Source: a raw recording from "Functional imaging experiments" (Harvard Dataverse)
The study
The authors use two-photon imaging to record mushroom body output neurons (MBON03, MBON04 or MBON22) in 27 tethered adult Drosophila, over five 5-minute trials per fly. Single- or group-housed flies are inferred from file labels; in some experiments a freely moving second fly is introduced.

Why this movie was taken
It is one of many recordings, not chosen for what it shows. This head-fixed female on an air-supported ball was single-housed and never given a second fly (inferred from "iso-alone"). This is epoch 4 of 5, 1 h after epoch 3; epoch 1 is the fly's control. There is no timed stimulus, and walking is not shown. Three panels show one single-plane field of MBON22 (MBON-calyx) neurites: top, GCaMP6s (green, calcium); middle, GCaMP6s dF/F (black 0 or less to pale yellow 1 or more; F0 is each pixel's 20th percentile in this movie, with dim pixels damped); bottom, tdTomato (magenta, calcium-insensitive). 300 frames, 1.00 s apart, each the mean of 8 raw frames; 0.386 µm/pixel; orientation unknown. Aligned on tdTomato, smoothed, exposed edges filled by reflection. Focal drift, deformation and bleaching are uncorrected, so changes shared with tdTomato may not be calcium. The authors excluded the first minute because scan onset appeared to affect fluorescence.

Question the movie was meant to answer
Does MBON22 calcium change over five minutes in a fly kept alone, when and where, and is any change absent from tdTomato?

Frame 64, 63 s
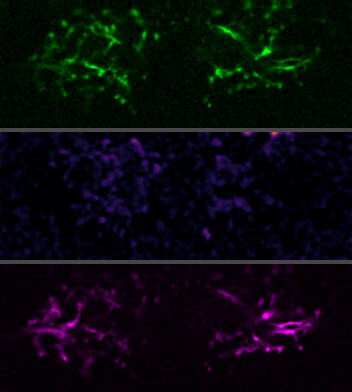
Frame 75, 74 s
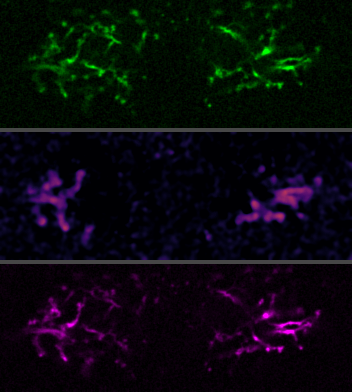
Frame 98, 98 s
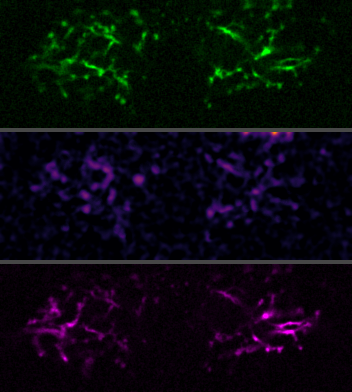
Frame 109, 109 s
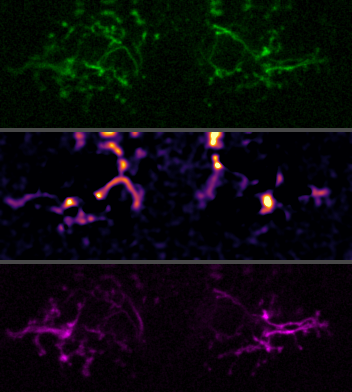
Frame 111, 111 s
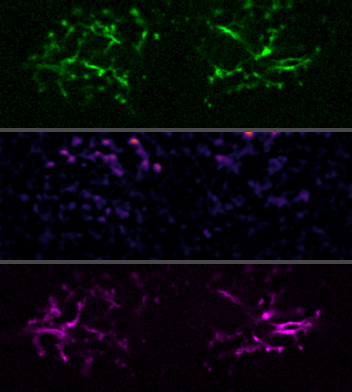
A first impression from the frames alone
Lateral dendrites of the two hemispheres change calcium almost as one unit without a timed stimulus. Frames: both lateral territories rise together at 74-76, 214 and 257 s and are low together at 63, 146, 171 and 292 s. The notes give a left-right correlation of about 0.97 in stable frames. Shared motion is a poor cause because tdTomato is steady and the medial neurites do not follow. Inference: the cause could be a common brain-state input, coupling between the two sides, or a single neuron reaching both calyces. In the last case the lateral set would be one bilateral cell.

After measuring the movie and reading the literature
Mirror-image fly neurites flicker as one unit
In one resting fly, the outer labelled neurites on the left and right of the brain brightened and dimmed together in all 114 of 114 large swings over five recordings, with no delay detectable at one-second sampling; why they do so was not tested.

A fly sitting alone shows slow calcium swings in neurites labelled as MBON22. The first reader noticed that the outer branches on left and right move together. In all five recordings of this one fly, 114 of 114 large swings are shared (15 of 15 in the main movie). Left-right correlation in the main movie is 0.99, with or without correction; shifting one trace gives at most 0.27. An artificial one-sided event is caught. Delays under about 0.1 s are beyond these one-second frames.

What went against it: tdTomato in the same arbors also correlates across sides (0.66-0.93) and explains up to 62% of GCaMP variance in one movie. Regressing each region's own tdTomato lowers the correlation to 0.79 there (0.63 with another version). The decisive check keeps only frames in which tdTomato is flat: correlation is 0.979-0.992 in all five movies, so focus and motion are not the main cause. The two sides are not perfectly identical; small differences exceed noise.

The inner neurites mostly follow another rhythm, though overlap with the outer set reaches about 0.45-0.59 in some epochs. They are synchronous with each other in the main movie (0.89), E3 and E5. In E1 and E2 this appears only after tdTomato is accounted for, the plain correlation being 0.17 and 0.03. I therefore claim it less firmly than the outer lock.

Inner and outer sets also differ about fourfold in GCaMP:tdTomato ratio, matched across sides, with a bimodal distribution. Two cell types, or differing expression or resting calcium, would both fit.

Why do the sides move as one? That is untested. The reader assumed left and right calyces. The arbors are about 45 um wide with centres 66 um apart, which I think too close for two calyces; that is general knowledge, and I found no paper here giving the distance. The nearest paper opened says MBON-calyx sends terminals to the crepine on both sides, and larval neurons from the same driver wrap both medial lobes and contact each other. If this is that output zone, synchrony is expected from wiring: about 55%. No crossing neurite is visible. Common drive to separate cells is the main rival (25%); coupling 10%; a single unpaired cell 7%.

The record reports no left-right comparison; the paper was not found. What is left as new is a measured spontaneous left-right lock in one animal, probably ordinary anatomy. It also warns that one mask here would pool two signals. Needed: imaged depth, treadmill trace, single-cell labelling and other flies.

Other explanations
1. Separate left and right cells under common brain-state or walking drive, about 25% as sole cause. For: slow swings, no lag; walk-linked activity is widespread (passages). Against: requires r about 0.99 with 114/114 swings shared, while the medial set is weakly related. Untested: no treadmill trace here. Synchrony alone cannot exclude it.

2. Coupling between left and right cells, about 10%. For: larval a1-to-a1 contralateral synapse. Against: no adult evidence found. Untested.

3. One unpaired bilateral cell (the first reader's strong form), e.g. an off-target such as OA-VUMa2, listed as calyx-extrinsic, about 7%. For: unit-like signal, mirror symmetry, a ratio unlike the medial arbor. Against: MBON-calyx is one per hemisphere; thick smooth trunks. Slight left-right differences beyond noise do not count cells either way.

4. Motion, focus, laser power, background or processing, about 3%. For: lateral tdTomato correlates left-right at 0.66-0.93 and explains 15-62% of GCaMP variance. Against: r stays 0.979-0.992 in tdTomato-flat frames of all five movies; background ring is 3-5% of amplitude.

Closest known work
Nearest: PMC4273437 (opened). MBON-calyx/MB-CP1, one per hemisphere, dendrites in calyx, pedunculus and lateral horn, terminals bilateral in crepine. Same named neuron and the anatomical basis; no activity of it in the passages read. Left as new: the measured spontaneous left-right lock, in one fly.

PMC10225628 (opened): larval MBON-a1/a2 (MB242A), bilateral output round the medial lobes, contralateral a1-a1 synapse, odour responses. Differs: larva, odour-evoked; no left-right synchrony in passages read.

PMC12889419 (opened): larval mushroom body; Kenyon cells ipsilateral, modulatory neurons symmetric, some MBONs keep laterality. Differs: larva, unilateral odour.

PMC10168698 (opened): walk-linked brain-wide activity with mirrored components. Differs: no MBON22 in passages read.

PMC7909955 (opened): adult connectome listing MBON22. No synchrony in passages read.

PMC10945696 (opened): MBON drivers; no MBON22 match. PMC8741211 (opened): APL in calyx; no calyx spacing found. PMC8298098 (opened): no MBON22 match.

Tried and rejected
Could processing make it? The 8-frame averaging and smoothing limit timing and hide lags below about 0.1 s, but act equally on the medial set, and circular-shifted traces reach only 0.27, so they do not create r = 0.99. Rigid alignment is shared by both sides; tdTomato-flat frames argue against it. Reflection fill affects edges only. It is one plane, not a projection; raw 8 Hz frames were not available, so this was not checked at source.
Shared regressors inflating the partials: lateral lock holds without regression (0.966-0.993 unprocessed); the medial lock in E1 and E2 does not (0.17, 0.03) and rests on regression (0.83-0.88) or tdTomato-flat frames (0.63, 0.76). Circular-shift maxima for partials: 0.19-0.35.
Circular pixel choice in a check: repeated with activity-blind ratio classes.
Stitched fields: no seam.
Second unit inside the lateral set: none evident; PC2 at most 9%, but it is side-biased in E1 and E2, where tdTomato also diverges.
Medial PCA: PC1 has no consistent sign across the midline in E2 (0.52, 0.50) and is weak in E1 (0.62 left), against a coherent medial unit there.

